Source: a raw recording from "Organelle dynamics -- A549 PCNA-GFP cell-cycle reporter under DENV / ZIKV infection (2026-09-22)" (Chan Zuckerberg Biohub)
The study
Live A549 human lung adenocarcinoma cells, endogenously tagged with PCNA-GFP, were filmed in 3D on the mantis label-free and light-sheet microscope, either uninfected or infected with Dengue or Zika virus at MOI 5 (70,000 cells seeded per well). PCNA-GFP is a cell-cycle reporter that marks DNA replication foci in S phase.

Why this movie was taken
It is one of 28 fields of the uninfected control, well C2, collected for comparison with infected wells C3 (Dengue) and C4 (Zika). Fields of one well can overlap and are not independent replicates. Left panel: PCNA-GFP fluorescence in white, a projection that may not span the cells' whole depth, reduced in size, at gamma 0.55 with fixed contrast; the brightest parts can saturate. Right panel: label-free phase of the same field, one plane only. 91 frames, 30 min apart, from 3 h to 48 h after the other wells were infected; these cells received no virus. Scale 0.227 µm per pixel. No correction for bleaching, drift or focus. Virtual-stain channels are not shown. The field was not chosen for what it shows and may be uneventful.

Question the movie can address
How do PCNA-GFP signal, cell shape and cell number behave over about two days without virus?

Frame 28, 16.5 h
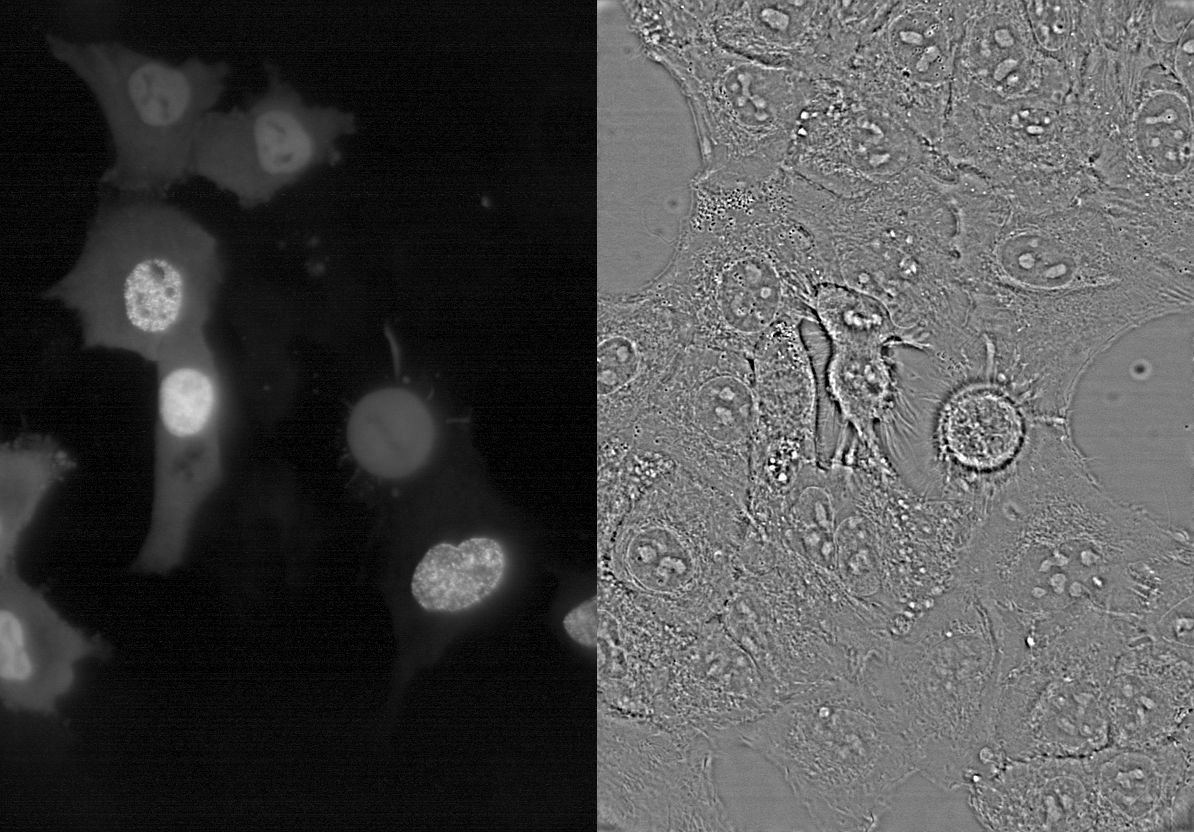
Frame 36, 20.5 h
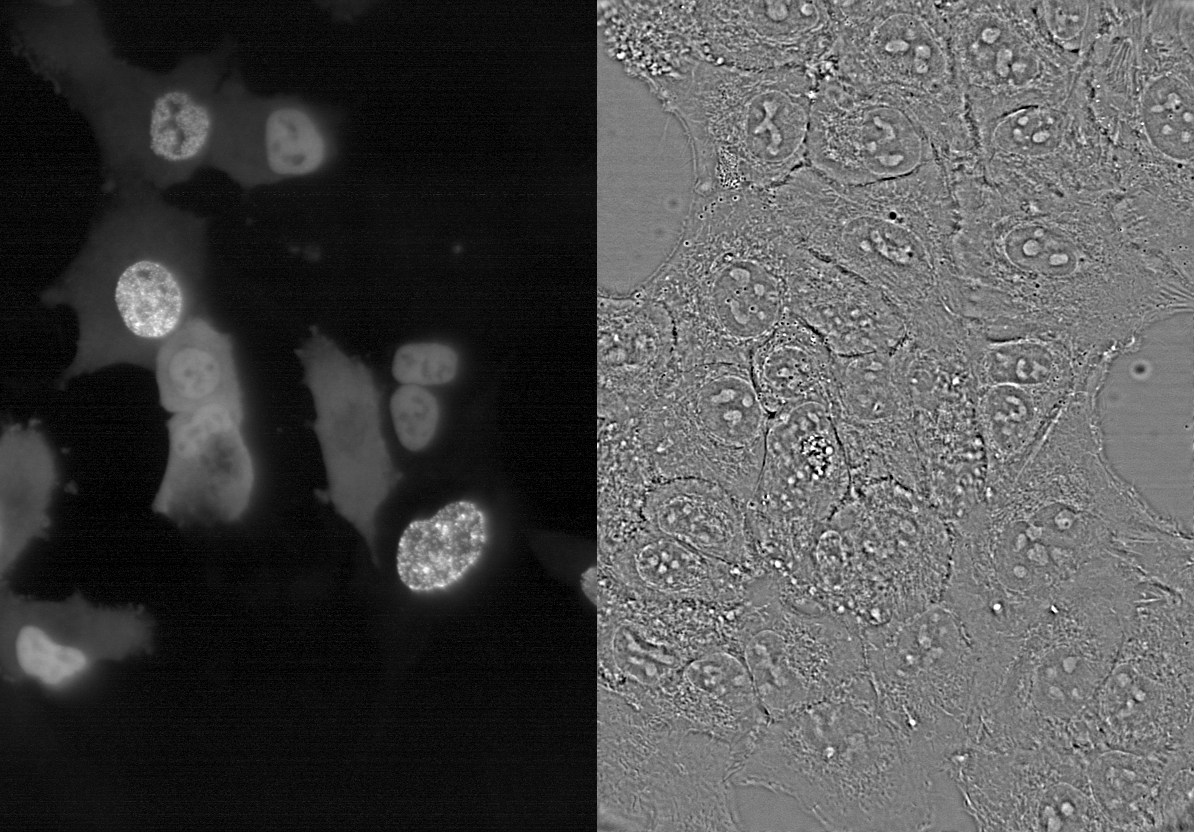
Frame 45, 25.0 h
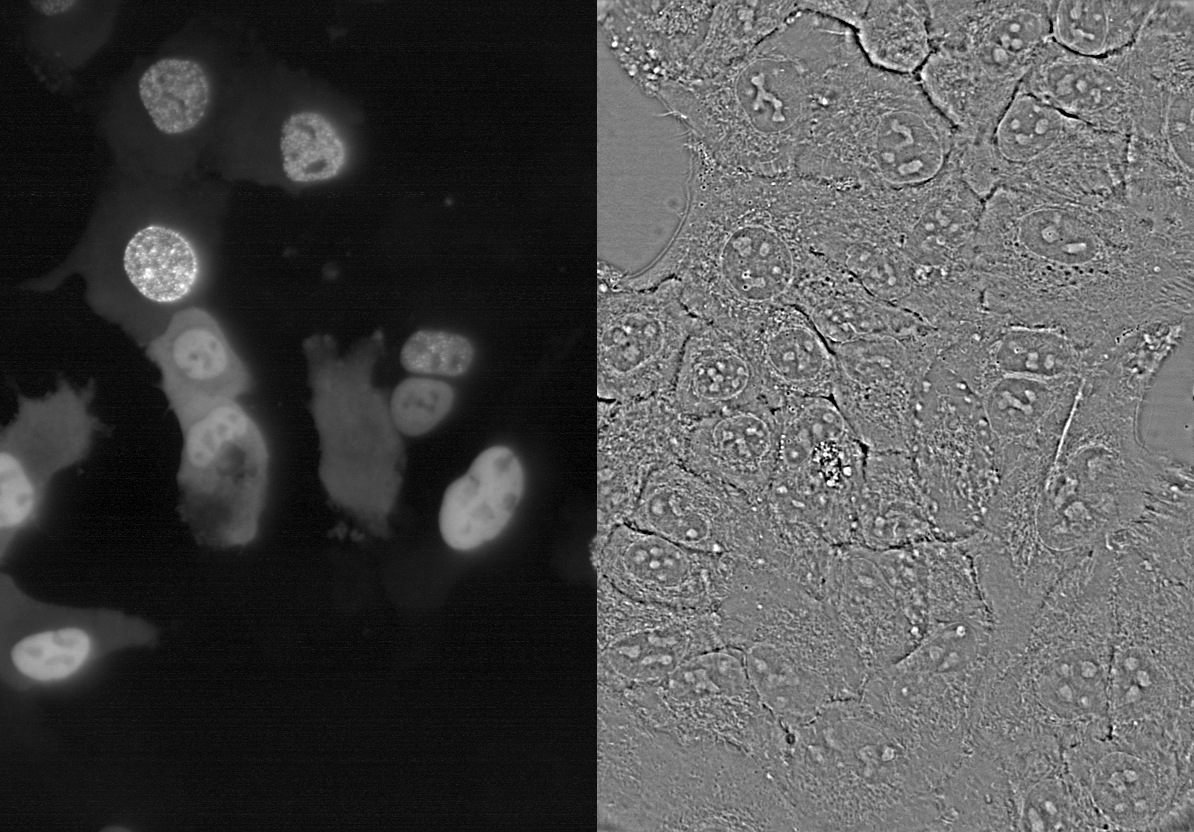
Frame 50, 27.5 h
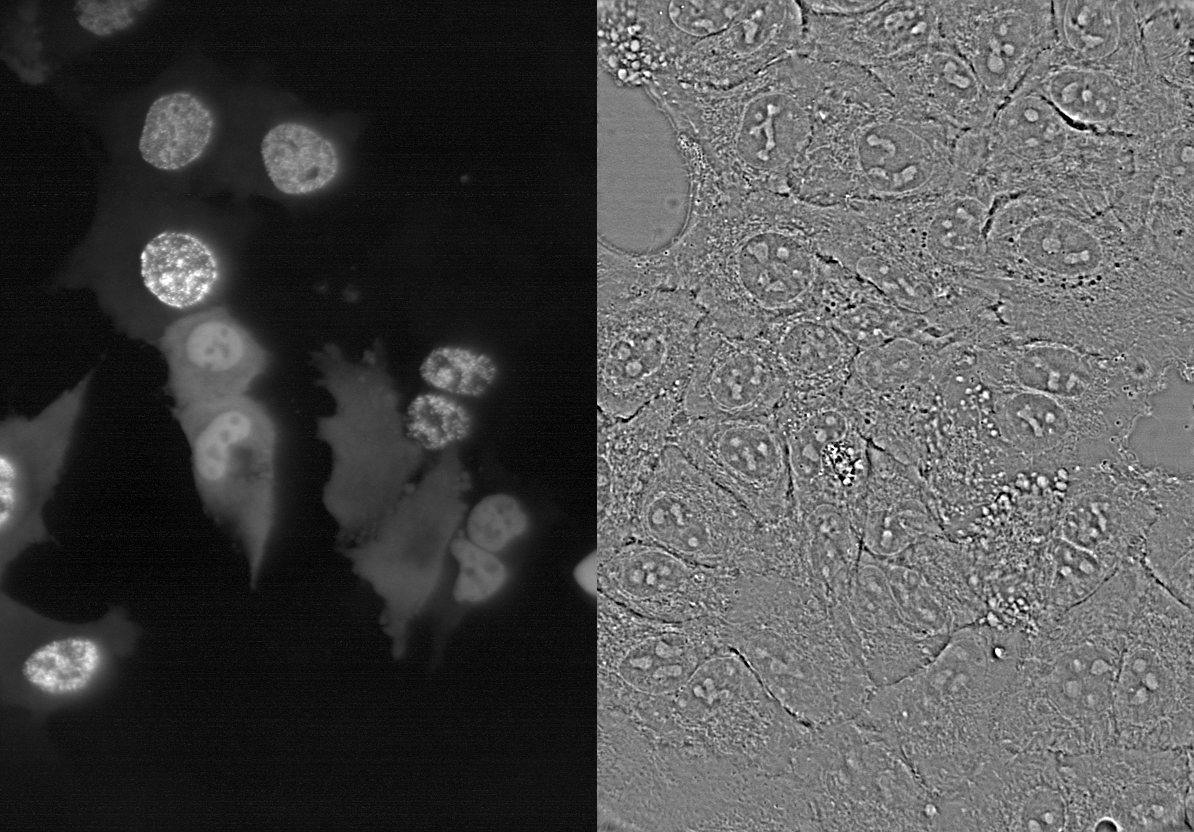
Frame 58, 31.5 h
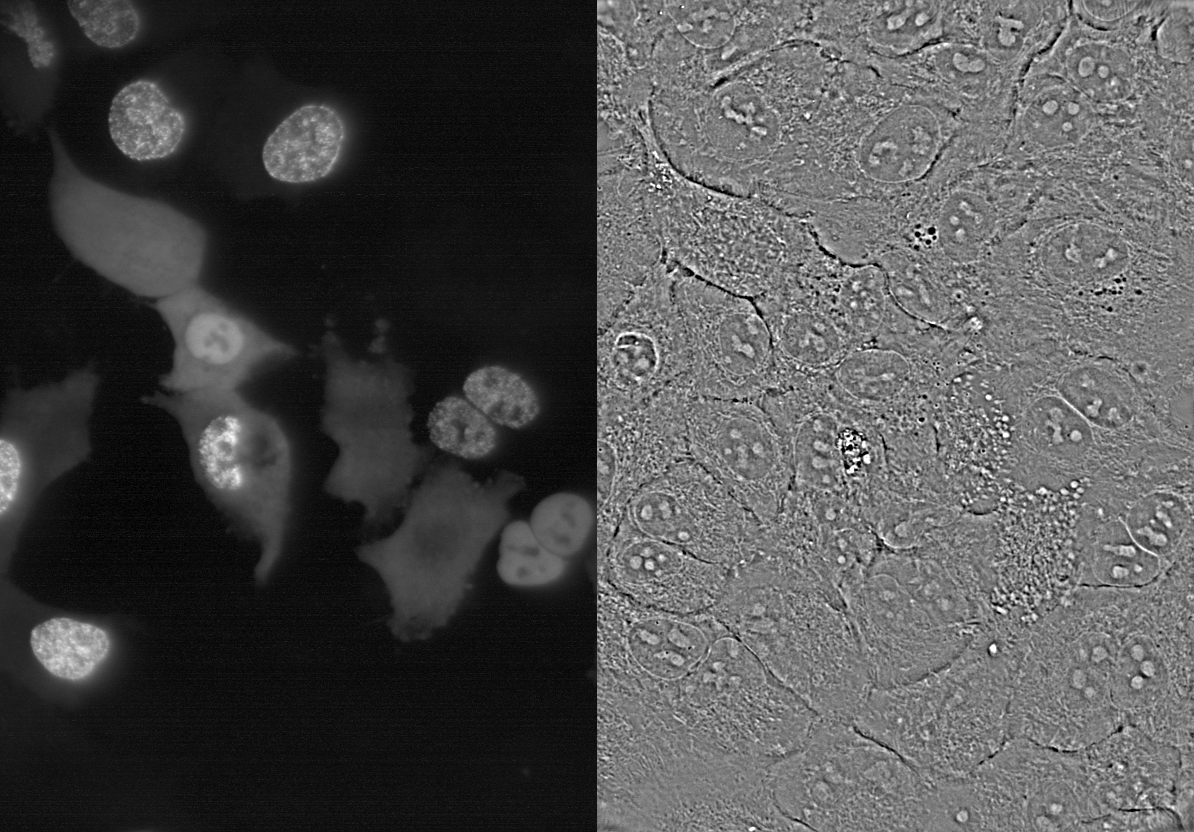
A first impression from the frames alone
Short G1 tends to go with long S, while total cycle time varies less. Timings from the notes: G1 of about 5, 7.5, 13, 14 and 15 h go with S of about 18.5, 14.5, 13, 11 and 11 h. The paired nuclei (G1 7.5, S 21.5 h) lie on the same side. Whole cycles of the upper sisters, left-edge sisters and vesicle-bearing daughter were only about 24-28.5 h. Established: a short G1 can leave fewer licensed origins and slow replication. Inference: cells that start S early may start under-licensed and make up the time later. Caution: very few related cells, a 48 h window that favours similar totals, and a left-hand cell (at least 10 h of G1, 17.5 h of S) that does not fit.

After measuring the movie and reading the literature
Early-replicating A549 cells sometimes replicate for longer
Among 18 uninfected lung cancer cells filmed from birth to the end of DNA copying, those that began copying soon tended to copy for longer, but the cells that were already waiting when filming began mostly did not fit, so no general rule is shown.

The tests that would decide this, tracking every cell in all control fields and measuring licensing, could not be run. The test with incompletely filmed cells came out against a general rule: the correlation falls from -0.82 to -0.16 (about -0.5 to +0.2).

A cell that starts copying DNA soon after birth might have fewer prepared origins and take longer. The first reader saw a hint of this in a few uninfected A549 cells, and its timings are right. PCNA-GFP turns focal and diffuse within one or two frames. Five ordinary cells of the main field run from G1 5 h with S 18.5 h to G1 15 h with S 11 h. The paired nuclei, with S 21.5 h, belong to a binucleate cell from a skewed division and are set aside.

In three more fields of the same well, 13 complete cells have the same sign but no significance (rho -0.48, p = 0.10). Pooled, 18 cells in 10 families give -0.77, family means -0.78 (p = 0.007), and G1+S varies by 2.2 h where independence predicts 4.1 h. The reader feared the end of the film had made this. It had not: 1% of swaps between cells would have been hidden, and simulated independent cells centre near zero. Projection or timing errors of a frame cannot make it either.

Three results go against it. All 4 left-censored control cells with G1 of at least 10 h have S of 16-21 h; two of them, neighbours in field 0084, do most of the damage, since without them rho is -0.75. Only 3 of 8 sister pairs differ in opposite directions, and without the upper sisters the within-pair slope is zero. The one complete cell in a Zika field had short G1 and short S. The left-censored cells may have been resting and so be a different population.

What is seen is an anticorrelation in 18 hand-picked complete cells of one well. Its cause is untested: nothing here reports MCM, DNA content or volume. Forced short G1 does lower licensing (PMC5720591) and lengthen S (PMC8860095), so the idea is plausible, not shown. The nearest direct test, with PCNA in 113-130 cells of each of three human lines, found phases uncorrelated (PMC6423720). What remains new is a possible exception in A549. No paper accompanies the data. The archive's lineage tracks for all 28 control fields, with family as the unit and both kinds of censoring modelled, would settle it.

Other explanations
1. Right-window selection alone (about 10%). Against: only 1% of G1-S swaps between complete cells would have been hidden; window-respecting permutation p = 0.0003, treating sisters as independent; independence simulation with shared sister values gives mean rho -0.05 and P(rho at or below -0.77) = 0.003, using assumed parameters. Neither test covers left truncation or hand selection of cells.

2. Under-licensed early starters (about 10%). For: cyclin E-forced short G1 lowers loaded MCM and slows synthesis and lengthens S. Against: 4 of 4 left-censored long-G1 control cells have S of 16-21 h; no within-sister trend without the upper pair; the one complete Zika-field cell has short G1 and short S. Needed test, MCM at S entry: cannot be run here.

3. Size or whole-cycle control (about 10%). For: totals vary little in 14 completed cells; added volumes in G1 and S-G2 are negatively related in HeLa. Against: in HeLa, larger cells at G1/S have shorter S-G2, which would not by itself lengthen S after an early exit from G1; HT29 S-G2 acts like a timer. Needed test, volume: not run.

4. Clonal, ploidy or changing-condition differences (about 10%, overlapping with the leading explanation). S falls with onset time (rho -0.72), though onset contains G1; birth time relates weakly to S (-0.32) and G1 (-0.13). Field means of S run from 14.2 to 19.3 h. DNA content is unmeasured.

5. Display or projection artefact (low). A projection that misses depth could hide the first or last foci and shift a boundary. One-frame errors at each boundary leave rho at -0.63 to -0.86, and entry and exit are whole-nucleus changes. Differences of 4-7 h in S are too large for this. Saturation is at most 0.1% of pixels in sampled frames. The left-edge upper nucleus is cropped and is the least secure.

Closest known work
Nearest: PMC6423720 (opened), the direct test with PCNA foci in 125 RPE, 130 U2OS and 113 H9 cells. It found no significant or strong (R2 above 0.1) correlation between any two phases in unstressed cells, though phases correlated between sisters. Same method and question; different cell lines, 10 min sampling and a far larger sample. What is left as new is only a possible exception in A549: 18 complete cells of one well, contradicted by censored cells.

PMC5720591 (opened): forced short G1 by cyclin E gives low MCM and slower DNA synthesis in RPE1; stem cells license fast despite short G1. Same direction, but induced.

PMC8860095 (opened): cyclin E overproduction shortens G1, lengthens S and underlicenses origins. A population comparison, not natural variation; it cites an earlier fibroblast report.

PMC6095894 (opened): size-related modulation of G1 and, in HeLa but not HT29, S-G2; does not test S alone against G1.

PMC5464964 (opened): endogenous PCNA reporter and G1 lengths; no G1-S correlation in the passages read.

PMC12373906 (abstract only): YAP shortens G1 and causes underlicensing. PMC7018508 (abstract only): cycle durations correlate within lineages.

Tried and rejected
- Automatic segmentation missed and merged nuclei; hand waypoints with recentring and visual strips were used. H1 and H2 swap in the tracks, so their boundaries were read from the images.
- Right-window truncation as the whole cause: rejected.
- Frame-timing error: rejected.
- Pooling the binucleate paired nuclei with ordinary cells: rejected.
- Infected field as a clean replicate: rejected; many cells deteriorate or die and only one complete cell was usable.
- p values that treat sisters as independent are not relied on.
- Not run: exhaustive tracking of all 28 C2 fields, blind scoring, MCM, DNA content, volume, a test for field overlap, a full model of left truncation. No calls remained.

